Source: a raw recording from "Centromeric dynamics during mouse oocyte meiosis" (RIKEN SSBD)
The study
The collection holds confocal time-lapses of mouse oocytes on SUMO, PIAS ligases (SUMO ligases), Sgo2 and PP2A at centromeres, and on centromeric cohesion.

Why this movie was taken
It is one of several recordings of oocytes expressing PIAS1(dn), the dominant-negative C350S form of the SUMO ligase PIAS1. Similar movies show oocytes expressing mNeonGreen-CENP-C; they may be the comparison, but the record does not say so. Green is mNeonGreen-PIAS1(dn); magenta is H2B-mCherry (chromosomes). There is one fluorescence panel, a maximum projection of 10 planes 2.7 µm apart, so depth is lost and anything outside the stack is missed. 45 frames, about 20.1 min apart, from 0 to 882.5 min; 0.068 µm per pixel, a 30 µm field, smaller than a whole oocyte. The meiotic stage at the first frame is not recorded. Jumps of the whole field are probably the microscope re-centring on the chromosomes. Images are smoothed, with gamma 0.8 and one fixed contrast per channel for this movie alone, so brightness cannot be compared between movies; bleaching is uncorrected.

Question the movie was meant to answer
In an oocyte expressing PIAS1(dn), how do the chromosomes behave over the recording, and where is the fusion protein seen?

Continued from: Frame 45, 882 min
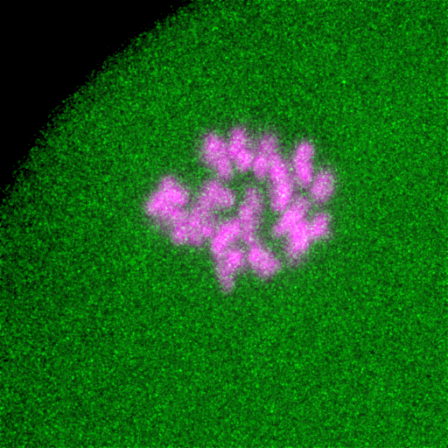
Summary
A mouse oocyte leaves prophase arrest, separates homologous chromosomes, then normally pauses in meiosis II with sister chromatids joined. Cdk1, microtubules and stepwise loss of cohesion normally drive this. At 0 min this oocyte still had its germinal vesicle, filled with PIAS1(dn) but less so in the nucleolus. By 20 min the nucleus had broken down and the protein had largely dispersed. H2B-mCherry chromatin condensed into separate bivalents by 60–80 min, which spread to about 23 µm and formed a transient ring at 160–181 min. The group then tightened to about 17–19 µm across by 321–401 min, probably seen partly down the spindle axis, while from 361 min the inner bivalents' shared axis swung steadily in one sense. They lined up in parallel at 421–441 min and formed a clear side-on plate at 461 min. By 481 min two chromosome sets had separated and the cell was dividing. The retained set packed together, without rebuilding a visible nucleus, and loosened by 562 min. It then rearranged in meiosis II until 882 min, probably as a plate seen nearly face-on, without visible sister separation. The spindle is inferred throughout.

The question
The movie answers this partly. In this oocyte, chromosomes condensed (20–60 min), aligned (461 min), separated in meiosis I (481 min) and remained condensed in meiosis II (602–882 min). Division about 7.5 h after envelope breakdown matches a CENP-C oocyte filmed on another day (also about 7.5 h); of three other PIAS1(dn) oocytes, two divided and one was still in meiosis I at 882 min. About 17–20 bodies late on fit joined sister pairs, though overlap, or sisters stacked along the line of sight, could hide single chromatids. PIAS1(dn) was nuclear at 0 min, then a weak cytoplasmic haze that brightened from about 221 min onward; it formed no visible centromeric foci or clear chromosomal enrichment, including through anaphase and telophase I, although a small bound pool could be lost in the noise. The movie cannot show whether SUMOylation was reduced, whether attachment was altered, or whether centromeric cohesion weakened. One oocyte without a matched control or centromere marker cannot settle these.

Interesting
1. PIAS1(dn) is near noise until about 200 min, brightens steadily through the rest of meiosis I, and keeps rising in meiosis II. Three other PIAS1(dn) oocytes show a similar overall rise, so stack position alone is an unlikely cause. Continued translation or reduced degradation could explain it. Blocking translation, and imaging free mNeonGreen in whole oocytes at matched depth, would test it.

2. Around the bivalents, the haze is weaker than in outlying cytoplasm, from about 80 min and by roughly half at 160–181 min; the difference fades by 461 min. The spindle region may exclude the protein, or crowding there may simply leave less cytosol. My confidence is moderate, given the noise and projection. Tubulin labelling with an inert mNeonGreen control would separate these.

3. The inner bivalents' projected axis swung through about 125° in one sense between 341 and 441 min, while outer bivalents circled only 10–20°, first against it and then with it. A spindle pointing nearly at the viewer and slowly changing its lean could do this; unstable attachments are another possibility. A clear plate appeared only one frame before separation, but an earlier plate could have been hidden by viewing angle, since a CENP-C oocyte that was already band-like looked similarly scattered face-on. The swing is fairly certain, its cause is not, and any link to PIAS1(dn) is speculative. Three-dimensional tracking of kinetochores and microtubules, beside wild-type PIAS1 and uninjected controls, would test it.

